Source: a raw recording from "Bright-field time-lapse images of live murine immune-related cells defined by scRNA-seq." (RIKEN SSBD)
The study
The depositors filmed single live mouse cells in bright field, isolated each with an automated cell picker, and profiled it by single-cell RNA sequencing, which gave its type. One set covers three cell lines (T cell, leukemia, hematopoietic progenitor); the other covers primary peripheral blood mononuclear cells (CD4+ T, CD8+ T and B cells).

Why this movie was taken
It is one of many recordings that pair a cell's appearance over time with its sequenced type, and was not chosen for any event. It shows one primary CD4+ T cell. Greyscale transmitted light, one focal plane, Nikon Ti2-E inverted microscope, 20x objective; there is no fluorescent marker, and brightness is optical contrast that depends on focus. 30 frames, 1 min apart, 0 to 29 min. The field is 32 x 32 µm, enlarged fourfold (bicubic) from 100 x 100 pixels to 0.08 µm per pixel, so fine detail is limited; contrast is fixed. The crop appears to be re-centred on the cell in each frame (inferred), so travel across the dish cannot be read. No treatment or control is recorded; medium, temperature and substrate are unknown.

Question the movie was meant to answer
What do the outline, size and internal texture of this cell look like over 29 min, and do they change?

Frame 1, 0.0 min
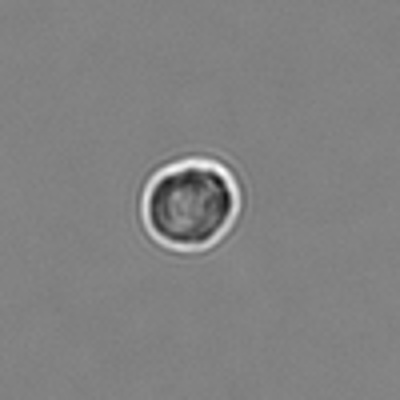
This primary mouse CD4+ T cell is a circulating helper lymphocyte. In such cells generally, a compact nucleus fills most of the volume, wrapped by a thin rim of cytoplasm holding the few mitochondria, the centrosome and the Golgi. Beneath the membrane, a cortex of actin, myosin and ERM linker proteins keeps tension on the surface and supports short microvilli, too fine to resolve here. Chemokine or antigen-receptor signals can loosen that cortex within minutes, letting the cell polarise into a leading edge and a uropod, and activation enlarges it over many hours. With no recorded stimulus, the movie asks how much shape and internal texture vary in one cell of known type over half an hour.

At the start the cell is rounded and unpolarised, roughly 6.5 to 7.5 µm across, a size that fits a small, probably resting lymphocyte. Its outline is not a perfect circle: one side is flattened and another carries a shallow indentation beside a low bulge, so cortical tension or attachment is probably uneven. The sharp, unbroken boundary suggests an intact membrane. The mottled interior may reflect chromatin and organelles, but defocus contributes to that texture and no nuclear edge can be assigned securely. No lamellipodium, uropod or large bleb is visible.

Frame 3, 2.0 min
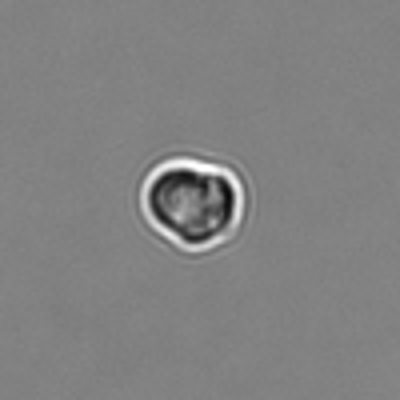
The T cell begins to reshape within two minutes, while staying about the same overall size. The slight indentation seen at the start becomes a shallow notch, only about 0.2 µm deep, by 1 min and persists at 2 min, setting off a rounded lobe, while the opposite side draws into a blunt corner flanked by straighter edges. Such furrows and bulges would be expected if actomyosin tightens in some patches of cortex and yields in others, redistributing cytoplasm at nearly constant volume. Part of the second minute's change is simpler: the main body turns in the plane by roughly 10 to 15 degrees. Rolling, which would present a different profile of an already uneven body, could explain more.

The interior reorganises too: a pale strip widens inside the lobe, next to a dark fold running in from the notch. This is probably cytoplasm collecting beside a displaced or indented nucleus, though a small focus shift could exaggerate it. The cell now looks lobed, but it has no distinct leading edge or uropod, so this is not yet clear migratory polarity.

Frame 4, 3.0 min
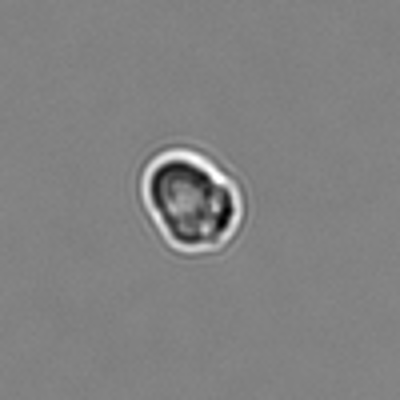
The T cell turns as a body by about a quarter to a third of a right angle, carrying its asymmetric architecture with it. The notch, the lobe it sets off, the blunt corner and several pale interior patches all shift round in the same direction. The earlier furrow and lobe are therefore the same structures in a new orientation, so turning explains much of this minute's change. Passive drift in the medium or uneven traction on the substrate could each turn the cell, and the movie cannot separate them.

Rotation is not the whole story: the body also becomes modestly longer and narrower, and the lobe now looks like a smaller cap behind a row of pale patches. A weak spot in the outline opposite the notch hints at a shallow constriction around the lobe's base, probably from local cortical contraction, with cytoplasm or organelles beside the nucleus. Tilting could mimic this. The cap resembles an early uropod, but without an opposing lamellipodium it does not establish polarity.

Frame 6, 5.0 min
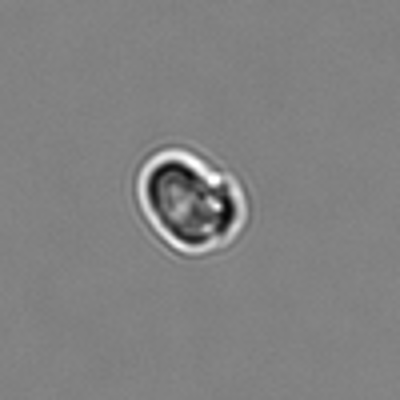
The T cell is separating into two mechanical domains: a smooth oval main body and a broad, shallow cap. Orientation barely changes, so rotation in the plane no longer explains the difference. The notch sharpens by 4 min and cuts deeper by 5 min, while the weak spot on the opposite side becomes a clearer step in the outline. That pairing supports the constriction suggested earlier, probably from an actomyosin band tightening unevenly, strongest at the notch.

The cap bulges slightly further beyond its base, and its edge loses contrast while the body's stays crisp. It may be thinning cytoplasm pushed outward where the cortex yields, or it may have tilted to another height. Pale patches, perhaps organelles or membrane folds, stay clustered at the junction, and the one beneath the notch brightens and stretches. The smooth body probably holds the nucleus. The cap could be a broad front protrusion as readily as an early uropod; without visible travel, its polarity remains unresolved.

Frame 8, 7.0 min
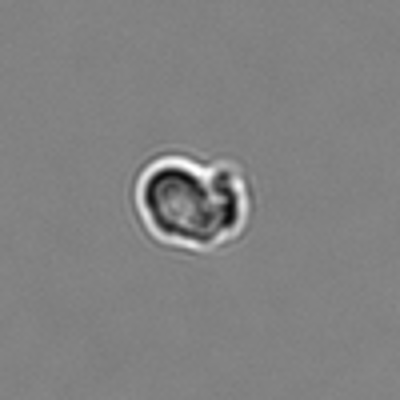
The T cell's cap is now making a protrusion of its own: a small knob rises from its shoulder beside the notch. It is a faint bump at 6 min and a distinct bud about 1.5 to 2 µm wide by 7 min, so it grows over at least a minute. Local actin assembly could push it out, or pressure could inflate a bleb where cortex detaches; in T cells made to bleb by depleting Arp3, blebs expanded over about 19 s and retracted over about 32 s (PMC7028084), too fast for this sampling to rule out.

Between 6 and 7 min the whole cell also turns by nearly 20 degrees, opposite to its turn at 3 min. Back-and-forth turning fits uneven attachment, or rocking in the medium, better than steady spinning.

As the knob rises, the notch becomes a cleft about 1.6 µm deep, with a pale channel running in from it to where the bright patch lay. That patch was therefore probably infolded surface rather than an organelle. The main body stays smooth along most of its edge, but its far flank straightens and then dents slightly. Surface activity concentrated on the cap mildly favours a protrusive front over a uropod, though tilting could contribute and direction remains untested.

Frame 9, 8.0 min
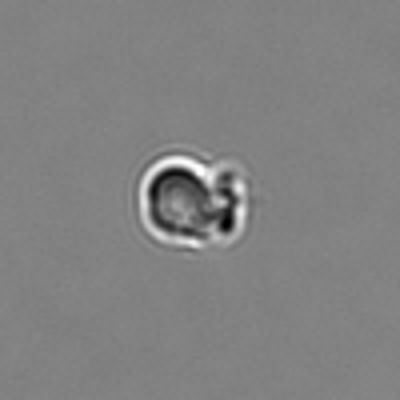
The T cell tightens the waist between its two domains, so the cap is now joined to the body by what looks like a narrow neck. The shallow step opposite the notch becomes a pale gap, while the cleft on the notch side stays deep; a dark bridge remains between them. Indentation from both sides strengthens the case for a contractile cortical band, although tilting could still exaggerate the gap.

The main body rounds up as its tapered end beside the cap disappears, as expected if surface tension reshapes a compartment dominated by a stiff nucleus. The cap becomes a narrow, uneven band: its knob persists at similar size with softer contrast and its outer edge dips slightly. The dark band that has lined the cap's outer face since 3 min now gathers at the end away from the knob into a compact lobe, perhaps thicker cytoplasm or a focus effect. The knob's persistence mildly favours actin support over a brief bleb. The lobed cap no longer resembles a broad front, which weakens my earlier preference; uropod-like remodelling or blebbing under stress remain possible.

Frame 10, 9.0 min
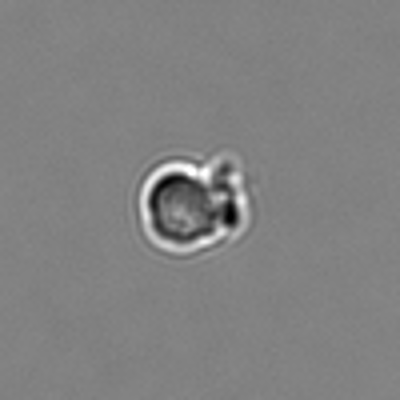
The T cell keeps its two-domain form, but the cap and knob swing round the main body, with the knob now projecting beyond the shoulder. The compact dark lobe shifts the same way, and the body's flattened flank tilts with it; a turn of the whole cell by about 14 degrees, in the same sense as at 7 min, accounts for most of the change. The knob lengthens only slightly: its tip lies about 0.3 µm farther from the body's centre, while the cleft beside it stays near 1.4 µm deep. Surviving at least two minutes after it became distinct, it fits an actin-supported protrusion better than a single quick bleb, although repeated blebbing at one site is not excluded.

The waist does not tighten further: opposite the notch, the pale gap gives way to a more continuous edge with a shallower step. My contractile-band reading therefore needs caution, as tilt or focus may have exaggerated that gap. The pale pocket looks less openly joined to the cleft, perhaps because the knob's base now lies against the body. The body stays compact, and its far edge becomes gently scalloped, probably through uneven cortical tension.

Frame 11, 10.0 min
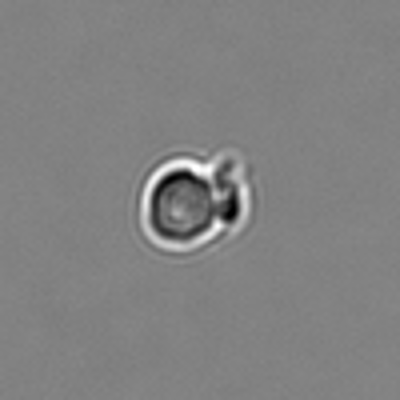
The T cell's main body rounds into a more compact, self-contained compartment, while the cap stays attached by a short, narrow neck. The body's scallops smooth out within the minute, so they were brief surface undulations, as expected if local cortical contractions relax. Its edge facing the cap is now continuous on both sides of the neck, and the pale gap opposite the cleft returns. With little further turning, this partly restores the contractile-waist reading I weakened at 9 min, although a focus shift could also sharpen that edge.

The cap reorganises without growing much: its dark lobe broadens along the outer edge, and the dip between lobe and knob becomes shallower. Cytoplasm has probably been redistributed within the cap, perhaps drawn in behind the nucleus-containing body as in a uropod. The knob keeps about the same length, so its extension has stalled but it has not retracted; three minutes of persistence further favours actin support. No opposing leading edge appears, so migratory polarity is still unproven.

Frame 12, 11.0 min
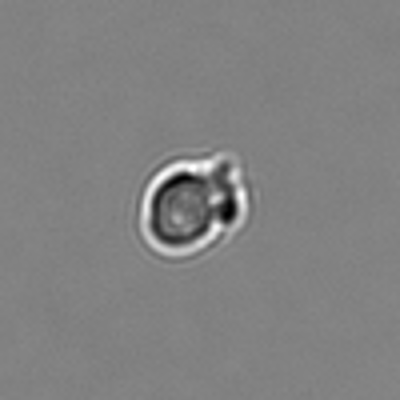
The T cell partly reverses the separation of its two domains: on the cleft side the main body loses its closed, rounded edge and broadens toward the base of the knob. The cleft becomes shallower, and a grey zone now links the body to the knob, while the original neck persists beside the dark lobe. The pale pocket is left as a compact bright spot between these two links, as expected if a surface fold is being pinched off from the cleft as its sides come together. Local relaxation of cortical tension could let cytoplasm flow back across this side of the waist; tilting that overlaps body and cap in projection would look similar.

The compact body at 10 min was therefore a passing state, and any contractile band must be adjustable rather than steadily closing. The knob stands out less mainly because its surroundings fill in, with little sign of retraction. The dark lobe barely changes, so remodelling is concentrated on the cleft side.

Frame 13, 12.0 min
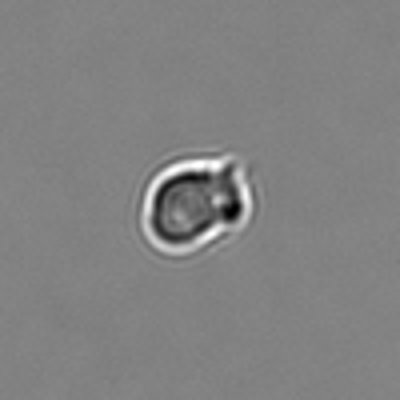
The T cell continues to merge its two domains, and the waist now relaxes on both sides. The cleft fills further, and the indentation beside the dark lobe, unchanged a minute ago, opens into a nearly straight slope with only a small step. The main body tapers into a broad connection with the cap, giving the cell a pear shape, slightly longer along that axis. Lower cortical tension around the waist would let cytoplasm spread into the junction, and a stiff nucleus would keep the wide end round. Tilting could still contribute.

The knob narrows to a short, pointed tip, so it is probably now being partly resorbed as its base merges with the shoulder. The bright spot becomes rounder and stays inside the junction, consistent with an enclosed surface fold, although a vesicle or refractile organelle again becomes plausible. The dark lobe stays compact. The pear shape resembles a body with a blunt uropod, but no leading edge forms opposite it.

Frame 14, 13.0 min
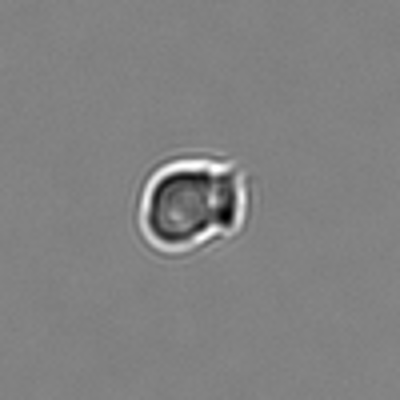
The T cell draws its cap back toward the main body, and the knob is almost fully absorbed. The pointed tip of a minute ago is now only a corner on the cap's shoulder, and the cap's bulging outer edge flattens into a short, nearly straight face, leaving the cell slightly more compact. Loss of the actin probably supporting the knob, together with restored cortical tension, would produce this. The outline is faint at that corner, so a thin remnant could still project out of focus.

The two domains do not finish merging. A small inward step returns beside the dark lobe, with a slight dip on the old cleft side, so the relaxation at 12 min was partial and the waist is still adjusting. The rounded bright spot stretches into a streak along the junction, favouring a surface fold over a vesicle. The dark lobe stays compact, and the body's rounded far end stays smooth, with no leading edge.

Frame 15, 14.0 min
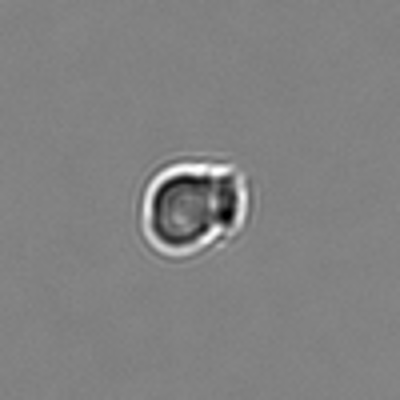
The T cell largely holds its compact two-domain shape this minute, so the fast reshaping has slowed. Along the old cleft side, body and cap now share a nearly straight edge with only a faint break where they meet, and the outline at the former knob's corner is more continuous. That fits the knob's near-complete absorption and makes a sizeable out-of-focus remnant less likely.

The cap's outer face bows out slightly again, so the flattening at 13 min was brief, perhaps as cortical tension there eased. The junction's bright streak dims and blends into a pale line reaching toward the old cleft. This fits a shallow fold still marking the boundary, though focus could change its brightness. Beside the unchanged dark lobe, the step persists and a very faint tag appears just outside the outline. It could be a fine membrane process or an optical fringe, so it does not yet count as a new protrusion. The far end of the body remains smooth, without a leading edge.

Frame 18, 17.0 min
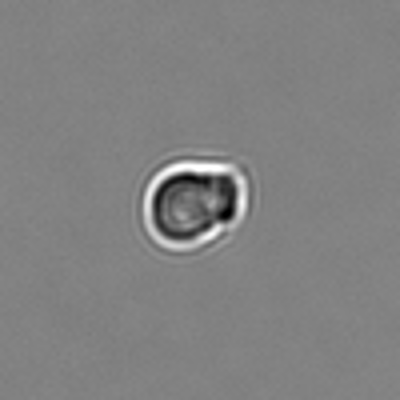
The T cell settles into a single, blunt pear-shaped body, with its cortex smoothing over the seam between its former domains. Through 15 min it hardly changes; then the outline closes around the former knob's corner by 16 min, and the faint break on the old cleft side disappears by 17 min. Recovered cortical tension, with the knob's remnant fully resorbed, would explain this, though a slight focus or tilt change could also make the edge look more continuous. The waist is nearly gone, with only a small step left beside the dark lobe.

The faint tag there is lost by 16 min, so it did not develop into a protrusion. Inside, the pale streak shortens into a diffuse patch lying slightly toward the main body, probably as the fold opens out, although an organelle remains possible. The dark lobe persists, so the cap keeps a distinct interior even as the outline merges. Size and orientation hold nearly steady, and no leading edge forms: the cell is quieter, but still asymmetric.

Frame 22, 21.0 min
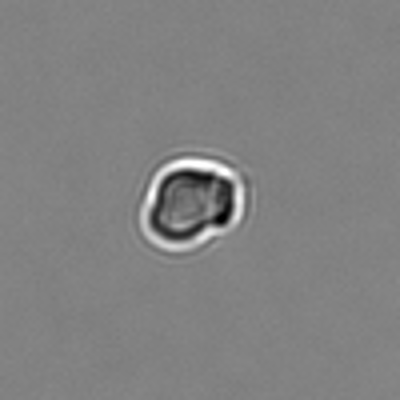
The T cell resumes active reshaping abruptly, between 20 and 21 min, mainly in the main body, whose far end had stayed smooth since 10 min. Until then the pear shape holds: by 19 min the whole cell turns about 10 degrees with very little change of form, so the sharper-looking corner and step are mainly the same features in a new orientation. Almost nothing moves by 20 min.

Then the cell's form changes more in one minute than in any before. The far flank moves inward by about half a micrometre to form a shallow dent, while the edges on either side bulge outward by up to 0.4 µm, setting off a broad, rounded lobe between this dent and the step. A local actomyosin contraction could pull in one patch of cortex while pressure pushes cytoplasm into its neighbours; a blunt protrusion beginning there could look similar. The body's inner pattern, recognisable since 12 min, is also replaced and its round inner contour becomes angular, so the body may have rolled or tilted on the cap, or the nucleus may be deforming.

The cap and its dark lobe stay in place, so whole-cell turning in the plane explains little. The calm at 17 min was a pause, and a leading edge is still not established.

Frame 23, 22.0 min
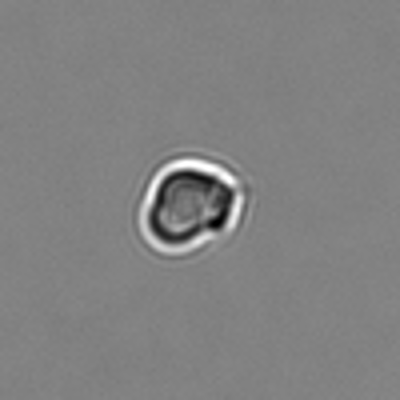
The T cell keeps most of the form it took a minute ago while reshaping the cap again. The dent in the far flank becomes slightly shallower but does not disappear, so it was not a contraction that relaxed within the minute; a lasting change in the body's cortex, or in how the body lies, fits better. The broad lobe beside it remains but does not clearly extend, which weakens the idea of a protrusion starting there. The body's interior also largely keeps its new pattern, as expected if it had rolled or tilted and then settled.

The cap swings slightly around the body, carrying the dark lobe with it. Its outer face flattens, and the former knob's corner sharpens to a blunt point where the outline breaks, much as at 13 min. Uneven tension or renewed actin assembly at this recurrently active site could produce the point, though tilt could too. A pale patch brightens beside the dark lobe, perhaps a refolding junction. Polarity remains unresolved.

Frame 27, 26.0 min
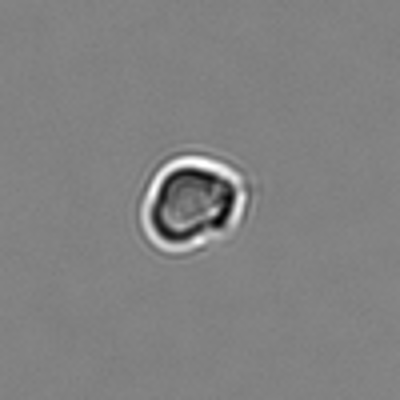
The T cell holds its two-domain shape for four minutes while slowly altering the boundary between body and cap. Size and orientation hardly change, and the far flank keeps its shallow dent of about 0.2 µm, so the body has settled into its new form and the remodelling is local. Beside the dark lobe the outline breaks more clearly between body and cap, most distinctly at 25 to 26 min. The indentation there does not steadily deepen, however, so a small tilt or height difference between the two domains explains the break as readily as cortex tightening at the old waist. Inside, the pale patch sharpens from 24 min into a bright streak between body and lobe, which fits the junction refolding; a refractile organelle or slight focus change could also produce it.

The dark lobe becomes more continuous with a dark band along the cap's outer face, perhaps from cytoplasm redistributing there. The former knob's corner keeps its point through 25 min, then blunts slightly without growing a new knob. This activity fits slow adjustment of the cortex better than sustained protrusion, and no leading edge appears opposite the cap.

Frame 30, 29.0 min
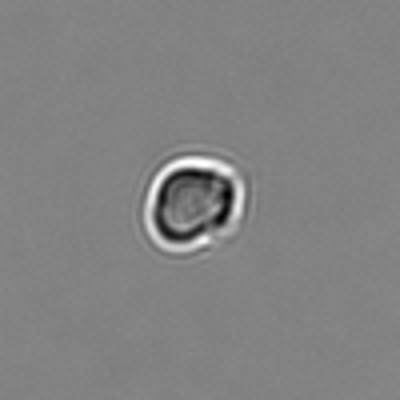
The T cell ends the recording by rounding up modestly, and its old waist becomes shallower. The bright junction streak gradually dims, and through 28 min the dent in the far flank fades. By 29 min the former knob's corner is blunter, the cap's outer face curves more smoothly, the far flank is straighter and the indentation beside the dark lobe has fallen to about 0.2 µm. Cortical tension evening out around the cell would explain this, with the junction fold partly opening; slight tilt or focus drift could contribute. The outline still breaks beside the dark lobe, so the two domains remain distinguishable.

Over 29 min the cell kept roughly the same size and an unbroken body, while its outline and internal texture changed repeatedly, mostly in the first 13 min and then once abruptly between 20 and 21 min. The knob grew and was resorbed, and the waist tightened and relaxed, which fits a live, adjustable actomyosin cortex. No stable leading edge formed, so neither migration nor activation is shown, and the cause of the reshaping remains unknown.

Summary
This primary CD4+ T cell probably shapes itself by balancing actomyosin tension in its cortex against internal pressure and a stiff nucleus. It began rounded at 0 min, then a notch deepened over 1 to 5 min and divided it into a smooth main body, probably holding the nucleus, and a smaller cap. A knob budded from the cap at 6 to 7 min, lengthened slightly by 9 min and was almost absorbed by 13 min. Its survival for several minutes fits actin support better than a single bleb; blebs in Arp3-depleted T cells come and go within about a minute (PMC7028084). The waist tightened by 8 min, fluctuated, then relaxed from 11 min, leaving a blunt pear shape by 17 min. After this calm the body changed abruptly between 20 and 21 min, the largest single-minute change of form: its far flank dented, its edges bulged and its inner pattern was replaced, by local contraction or by rolling. The shallow dent then faded slowly, mostly after 25 min. The cell was modestly rounder at 29 min but still two-domained. It also turned back and forth, about 25 degrees by 3 min and then nearly 20 and 14 degrees the other way by 7 and 9 min; tilting may have contributed, and no stable leading edge formed.

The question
The movie answers this partly. The outline clearly changes: nearly round at 0 min, notched and knobbed at 7 min, two-domained at 11 min, pear-shaped at 17 min, dented at 21 min and compact but stepped at 29 min. Size changes little: the projected area rises by about 10 to 15% by 6 to 7 min and is back near its starting value by 17 min, although one focal plane cannot give volume. Proportions change more, from about 7.5 by 6.5 µm at 0 min to about 8.5 µm long between 5 and 12 min, partly through the knob. Internal texture changes from diffuse mottling, through strong bright and dark patches at 3 to 7 min, to a smoother body beside a dark lobe, with a bright junction patch that comes and goes. Those changes are visible, but their identity is not, because focus, tilt and limited resolution also affect contrast.

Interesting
1. The cap's corner is repeatedly active: the knob from 6 min, an open corner at 13 to 15 min, then a renewed point from 22 to 25 min. It could be a lasting cortical weak spot or a uropod-like pole. Confidence is moderate for recurrence and low for cause. Imaging F-actin, myosin and ERM proteins every few seconds would separate blebbing from actin-driven protrusion.

2. The dark lobe stays in the cap from 8 to 29 min while the outline changes around it, having gathered from a dark band present since 3 min. It could be mitochondria, Golgi and centrosome gathered behind the nucleus, or simply thick cytoplasm. Confidence is high for persistence and low for identity. Live nuclear, mitochondrial and centrosome labels with z-stacks would test this.

3. Reshaping slows after about 13 min, apart from the abrupt minute at 20 to 21 min, which could mean recovery from handling, changing attachment or declining health. Confidence is moderate for slowing and low for cause. Comparing many cells with controlled temperature, substrate, light dose and a viability dye, with and without myosin inhibition, would help.

